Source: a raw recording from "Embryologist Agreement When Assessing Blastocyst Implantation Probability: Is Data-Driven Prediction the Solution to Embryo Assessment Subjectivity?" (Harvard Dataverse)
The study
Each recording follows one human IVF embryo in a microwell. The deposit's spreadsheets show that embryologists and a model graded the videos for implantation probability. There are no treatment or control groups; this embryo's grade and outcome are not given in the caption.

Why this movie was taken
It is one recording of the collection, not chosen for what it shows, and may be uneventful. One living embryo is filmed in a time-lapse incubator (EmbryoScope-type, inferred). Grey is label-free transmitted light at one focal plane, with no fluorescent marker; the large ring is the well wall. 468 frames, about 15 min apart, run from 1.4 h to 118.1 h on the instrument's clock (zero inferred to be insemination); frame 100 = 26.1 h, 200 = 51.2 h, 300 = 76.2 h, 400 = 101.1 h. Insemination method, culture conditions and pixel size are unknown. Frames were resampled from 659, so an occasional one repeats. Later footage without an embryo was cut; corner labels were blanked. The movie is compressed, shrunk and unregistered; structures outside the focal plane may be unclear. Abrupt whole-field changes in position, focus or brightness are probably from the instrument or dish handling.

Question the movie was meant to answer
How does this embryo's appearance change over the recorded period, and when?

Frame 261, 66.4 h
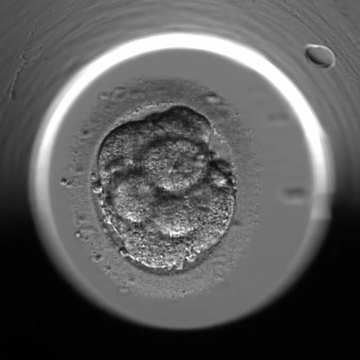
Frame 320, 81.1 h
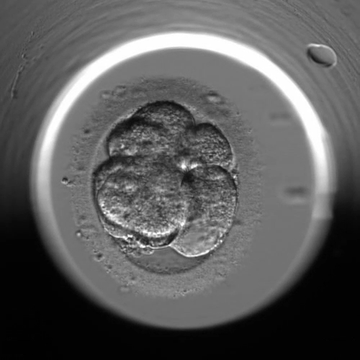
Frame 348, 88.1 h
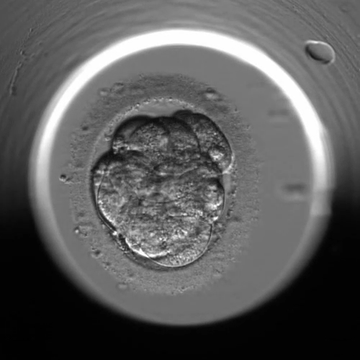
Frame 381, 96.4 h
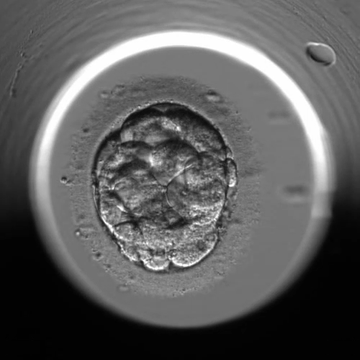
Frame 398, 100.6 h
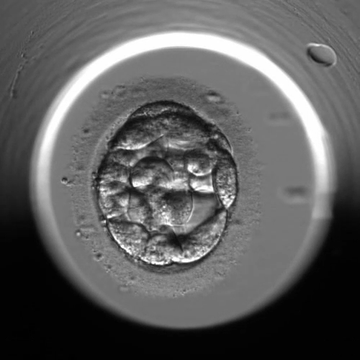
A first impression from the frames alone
Clear surface swellings are followed by a granule-poor domain that passes mainly to one daughter cell. Seen: at 67.9 h a pale, granule-free crescent bulges at the lower-left surface, which the notes do not mention. At 71.4 h a clear flap is at the lower right instead. By 74.6 h a sharply bounded granule-poor band lies inside the right-hand cytoplasm, and by 77.9-81.4 h it fills one pole of the long lower-right cell. The notch at 81.4-81.6 h leaves a granular cell and a pale one, and a pale lower profile remains through 91.4 h. Knowledge: blebs are briefly organelle-free, but they normally refill or retract within minutes. Inference: a cytoplasmic zone cleared of organelles for hours and then partitioned could give sister cells different mitochondrial loads. It could also dilute one cell before trophectoderm or inner-cell allocation. Continuity between the flap and the band is not shown.

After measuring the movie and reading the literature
Temporary clear patch in a compacting embryo cell
In one human IVF embryo of four filmed, a cell had a granule-poor patch for about four and a half hours, but after it divided neither daughter was clear, although one stayed somewhat less grainy than the other, so a lasting unequal share of cell contents is not shown.

No label, second focal plane or lineage trace exists, so organelle inheritance cannot be tested here. What can be tested is one clear domain, in one cell, through one division, in one of four movies.

During compaction the embryo shows three pale features that the first reader joined into one story. Frame by frame they separate. A swelling at the lower left (about 67.7-69.7 h) becomes granular in place. A clear flap lies outside the mass at the lower right from about 70 to 75 h. Meanwhile a granule-poor wedge appears inside the right-hand cell, beside a border with its neighbour. Flap and wedge coexist apart at 290-294, so the flap is not shown to become the wedge.

The wedge is real. At frame 294 its texture is 6.7, against 14.4 beside it and 14.1 outside it. A fixed box over this cell is clear over 12-25% of its area in 9 of 10 sampled frames from 74.7 to 79.2 h, against at most 10% in two control boxes in those frames. Against this, control boxes reach 17% at other times, earlier frames of the wedge are not distinguishable from random spots, and my regions at 301, 303 and 317 were spoiled by outlines.

The claim that one daughter keeps the clear cytoplasm is not supported. The lower pole was smooth just before the furrow (7.6-9.3), but the lower daughter then measured 11.6-12.8 at 322-324, the embryo's median, and was granular at 334-362. It looked pale at 330-332 only as a thin rim beneath another cell. One measurement goes the other way: the lower daughter was less coarse than its sister in all four frames after division (ratio 0.63-0.87). The sister's region is small with bright debris nearby, so a modest inequality is neither shown nor excluded. The box signal also faded about two hours before the furrow, so the loss may not be due to mitosis.

The best account is a temporary clearing of interphase cytoplasm, at least partly re-mixed by about the time of division; overlap in a single plane is the main rival. Cause and mechanism are untested. Of three other movies, one is a fair comparison and shows no match; one is fragmented and one ends too early.

The dataset record does not mention this, and its paper could not be read. The nearest published phenomenon is the cytoplasmic halo of human zygotes; mouse zygotes also redistribute mitochondria at mitosis. What remains is a single, later-stage, one-sided instance, and no evidence of lineage bias.

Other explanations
1. Overlap or change of plane (about 30%). For: an arc at y about 222 crosses the long cell at 316-320 and a neighbour covers its upper half; the pale profile at 328-332 is thin and under another cell. Against: at 294 the zone sits beside sharp granules in the same plane.
2. Persistent unequal granule inheritance (about 15%). For: lower/upper texture ratio below 1 in 4 of 4 post-division frames (0.63-0.87), and 0.63 at 325 is the same as before division. Against: the lower daughter is at the embryo's median and granular at 334-362; the upper ROI is small with bright debris nearby; texture is not organelle number.
3. Surface blebs feed the domain (under 3%). Against: flap and wedge coexist apart at 290-294 with granular cytoplasm between; the lower-left swelling is on the opposite side and fills in place.
4. Fluid or vacuole (about 2%): no round refractile boundary; granule strands cross the zone at 303-309.

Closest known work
Nearest: PMC8620661 (opened, passages), the cytoplasmic halo of human zygotes in time-lapse: granules move to the centre, the periphery becomes translucent, granules return before the first division (about 14 h in all). Same: label-free cytoplasm that clears and refills. What is left as new: a one-sided zone, beginning by a cell contact, in a compacting blastomere; one case only. It cites Van Blerkom 2000 on disproportionate mitochondrial inheritance in human zygotes (citation seen, not opened).
PMC12339001 (opened, passages): mouse zygotes redistribute mitochondria at mitosis and partition them evenly; Drp1 loss gives asymmetric inheritance. Labelled, mouse, one-cell.
PMC8836137 (opened, passages): human embryo fragmentation review; mentions blebs and more central mitochondria in fragmented embryos; not this event.
PMC5062000 (opened): cleavage polarity review; the search words matched only a reference.
PMC9627164 (abstract only): vacuoles on days 3-4; a different structure.
Ten searches found no report of this exact event; the library is incomplete.

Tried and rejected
Automated largest-low-texture-patch detector in four movies: it picked dark out-of-focus tops and overlaps, including in embryos without a visible clear zone, so it supports neither presence nor absence. Hand ROIs at 301, 303 and 317: contaminated by outlines. Repeated frames: none in 258-365. Global focus change: whole-embryo median texture 9.7-11.4 at 268-331. Flap-to-band continuity: rejected by eye. Brightness as a measure of clearing: rejected, because lighting is oblique. Excerpting and compression: the clip is one plane of a compressed, shrunk MP4; smoothing could erase faint granules but would not do so in one sharply bounded zone beside resolved granules over 19 frames. A single plane can, however, create the apparent pale or granular daughter. There is no projection or averaging; frames were resampled by nearest frame.

